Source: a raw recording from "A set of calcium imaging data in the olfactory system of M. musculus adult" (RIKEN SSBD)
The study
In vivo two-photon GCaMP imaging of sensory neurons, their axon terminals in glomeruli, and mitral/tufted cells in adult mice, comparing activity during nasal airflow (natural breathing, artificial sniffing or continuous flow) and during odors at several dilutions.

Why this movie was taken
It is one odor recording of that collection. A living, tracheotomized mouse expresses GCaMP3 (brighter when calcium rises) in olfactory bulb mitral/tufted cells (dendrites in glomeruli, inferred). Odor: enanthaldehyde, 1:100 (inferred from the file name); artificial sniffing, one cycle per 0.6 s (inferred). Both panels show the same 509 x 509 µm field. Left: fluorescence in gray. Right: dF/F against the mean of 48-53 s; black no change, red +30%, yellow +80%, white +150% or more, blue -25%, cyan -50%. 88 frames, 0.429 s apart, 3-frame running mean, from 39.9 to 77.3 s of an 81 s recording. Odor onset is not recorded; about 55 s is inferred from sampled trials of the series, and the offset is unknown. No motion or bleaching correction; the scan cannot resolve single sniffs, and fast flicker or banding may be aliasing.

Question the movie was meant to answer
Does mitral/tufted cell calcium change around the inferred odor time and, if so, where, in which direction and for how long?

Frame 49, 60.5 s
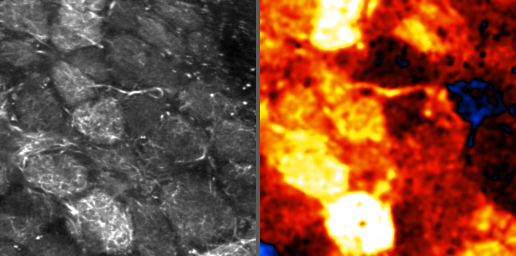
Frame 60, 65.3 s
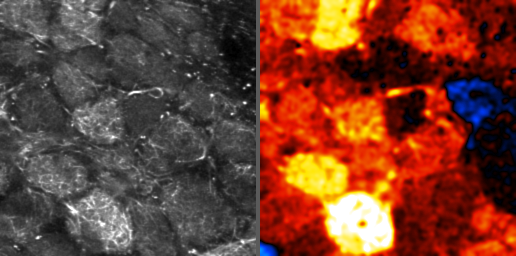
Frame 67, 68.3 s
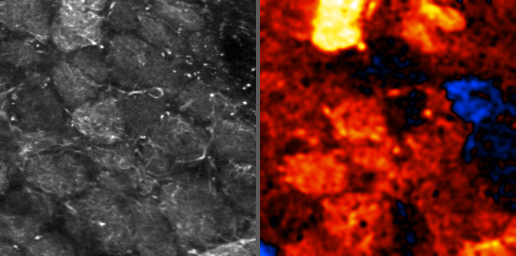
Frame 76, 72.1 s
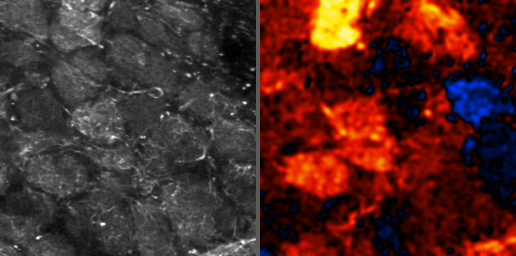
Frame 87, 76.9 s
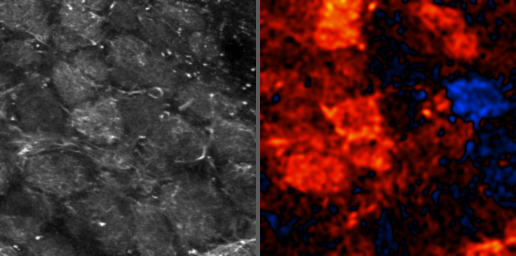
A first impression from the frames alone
Excitation switches to a level suppression that outlasts the inferred odor by about 10 s. Seen: the glomerulus rises to roughly +80%, crosses baseline near 60.1 s, and stays at about -10 to -13% from 62 s to the end with a border-following outline. It barely changes when other sites drop near 67 s, so the suppression does not follow the odor directly. Notes: it recurs more weakly in a second recording. Inference: loss of sniff-driven sensory release through adaptation, presynaptic inhibition, or a slow postsynaptic change after strong firing. The missing step at offset favours a slow state in the terminals or cells over inhibition driven by currently active neighbours.

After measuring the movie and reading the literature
One odor-excited glomerulus then dims below baseline
In a mouse smelling an aldehyde, one cluster of olfactory-bulb nerve endings first brightens strongly, then within about six to nine seconds becomes dimmer and steadier than before the odor, and stays so to the end of both recordings; why is untested.

One glomerulus at the right of the field does largely what the first reader said, in 2 of 2 recordings. It brightens to about +75 to +80%, decays over some 5 s, and goes below its pre-odor level until the recording ends. Using an area defined only from the other recording's excitation, it sits at -10% and -5% late and is below zero in 27 of 27 frames after 66 s in both. Of 39 other excited tiles, none ends below zero in both movies. It is a decay and slow creep, not a sudden switch, and only the adjoining stub of trunk takes part.

Lateral drift is about 0.2 pixel or less, and surrounding bright spots keep 94% of their contrast against 67% in the glomerulus. Two further focus tests did not discriminate, so a small axial shift stays possible. The averaging and the excerpt cannot create the drop, but they hide its recovery.

The cause is untested: there is no input imaging, drug, airflow-stop or no-odor trial. Two measurements favour loss of ongoing activity. Frame-to-frame flicker falls to 0.26 and 0.37 of its earlier value, lower than in 0 of 30 and 0 of 34 quiet tiles; a second flicker measure found 1 of 30 as low. And before odor this glomerulus is 12.7% dimmer in the second recording than in the first, lower than any of 56 tiles, although both recordings end at about the same level after field correction. The weaker second suppression therefore goes with a lower start. A carry-over between trials is inference, because file order is assumed and the glomerulus was still falling before the second odor.

Odor offset is not recorded. A sharp two-way change about 12 s after onset is the better candidate, but many sites decay at 58.5-61.5 s. If offset was near 60 s, this is ordinary post-odor suppression. At the 67 s event the target drifts further down while the corner glomerulus starts to recover. That weakens inhibition by the neighbours that fall then; others stay active, so it is not excluded. Mild late dimming also appears at two other sites.

Long post-odor suppression of excited mitral/tufted glomeruli is already reported in mice (PMC13066794), as are biphasic glutamate inputs (PMC8059884). The source paper could not be opened. What remains is one glomerulus whose dimming probably starts during odor and comes with less flicker and a shifting baseline: a new case of a known kind.

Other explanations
Mechanisms a-c can all produce the reading above and overlap. (a) Sensory adaptation, direct odor inhibition or presynaptic inhibition of the sensory input: 0.35. For: adaptation lasting minutes (PMC4585128); suppressive M/T calcium nearly always goes with less glutamate (PMC8059884). Against: no input measured. (b) Intrinsic or intraglomerular refractory state, including the end of a long mitral burst: 0.25. For: rat mitral bursts and silences of about 100 s (PMC4254087). Against: neighbouring cells burst asynchronously, but most of the glomerulus dims, after odor, in 2 of 2 trials; in that paper excitation tended to start bursts. (c) Inhibition from active neighbours: 0.2. Against: no recovery when 248 of 441 blocks fall at 67 s, while the odor-suppressed bottom-left corner starts to recover (-28.7 to -19.7%, then +0.9%; second movie -33.5 to -28.4, then -15.4%). For: the corner recovers slowly in the second movie, some neighbours rise after 67 s, and interneurons were not imaged. Weakened, not excluded. (d) Local focus change: 0.07. For: target texture slope 0.75 (main) is close to an unsuppressed control's 0.79 (center-top), and within the target the dimming tracks smooth baseline brightness more than excitation, so neither test separates calcium from focus. Against: border-following, surround spots keep 0.94, repeats. (e) Bleaching/indicator loss: 0.08, mainly for the lower start of recording 9. Against: 0 of 39 other excited tiles end below zero in both movies. (f) Odor ended near 60 s, so this is ordinary post-odor suppression: 0.25. For: many blocks have their steepest later change at 58.5-61.5 s (185 of 441 main, 192 of 441 second). For 67 s: abrupt two-way event about 12 s after onset in both.

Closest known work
Nearest: PMC13066794 (opened in passages): mouse M/T glomerular dendrites, 5 s odors; glomeruli excited during odor are suppressed afterwards, with odor-specific activity for seconds and, with repeats, through the interval. Same: sign reversal in excited M/T glomeruli, long duration. Differs: awake, GCaMP6f, suppression described after offset. What is left as new: one glomerulus in which dimming probably starts before offset, flicker falls with the level, and the starting level is lower in the companion recording. PMC8059884 (opened in passages): biphasic glutamate signals in 3.5% of glomerulus-odor pairs; shorter odors, input imaging. PMC4585128 (opened in passages): adaptation of evoked responses for minutes; not a lower resting level. PMC13116878 (opened in passages): patchy basal activity map; no odor-triggered silencing in passages read. PMC4254087 (opened in passages): long mitral bursts and silences, rat. PMC5719977, PMC11908152 (opened in passages): adaptation and suppression of M/T output; no matching lasting drop in passages read.

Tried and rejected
Rejected: whole-trunk suppression; an abrupt switch; lateral drift; uniform bleaching between recordings as sole cause. Against or limiting my reading: (1) some quiet controls also lose flicker, center-top in the main movie 0.97 to 0.42, and 1 of 30 quiet tiles matches the target with the 9-frame residual; my first draft understated this. Frame differences give 0 of 30 and 0 of 34. (2) Target pre-odor flicker is high but not unique: 1 of 30 and 2 of 34 quiet tiles are as high (frame differences), 6 of 30 with the residual. (3) Texture loss is not specific (0.75 against 0.79 in a control). (4) Pixel regression did not separate focus from calcium. (5) Pre-odor decline in recording 9. (6) The touching right-lower glomerulus dims slightly too (-3% in both) and the lower-left site reaches about -8 to -11% late in recording 9 only, so mild late dimming is not unique to the target. (7) The bottom-left corner is suppressed more deeply, but during odor without prior excitation. First registration attempt failed on an unsupported argument, rerun in a check.
Could processing have produced it? The 3-frame mean blurs onset by about 0.4 s and lowers flicker equally before and after, so it cannot create the drop. dF/F division by the 48-53 s baseline could turn a high baseline into apparent suppression, but the drop is also in the gray panel and below the 40-44 s level. The unsubtracted detector offset shrinks dF/F. The excerpt stops at 77.3 s, so recovery is unseen. Gamma and 8-bit display limit absolute levels. A single optical plane leaves axial shift possible.

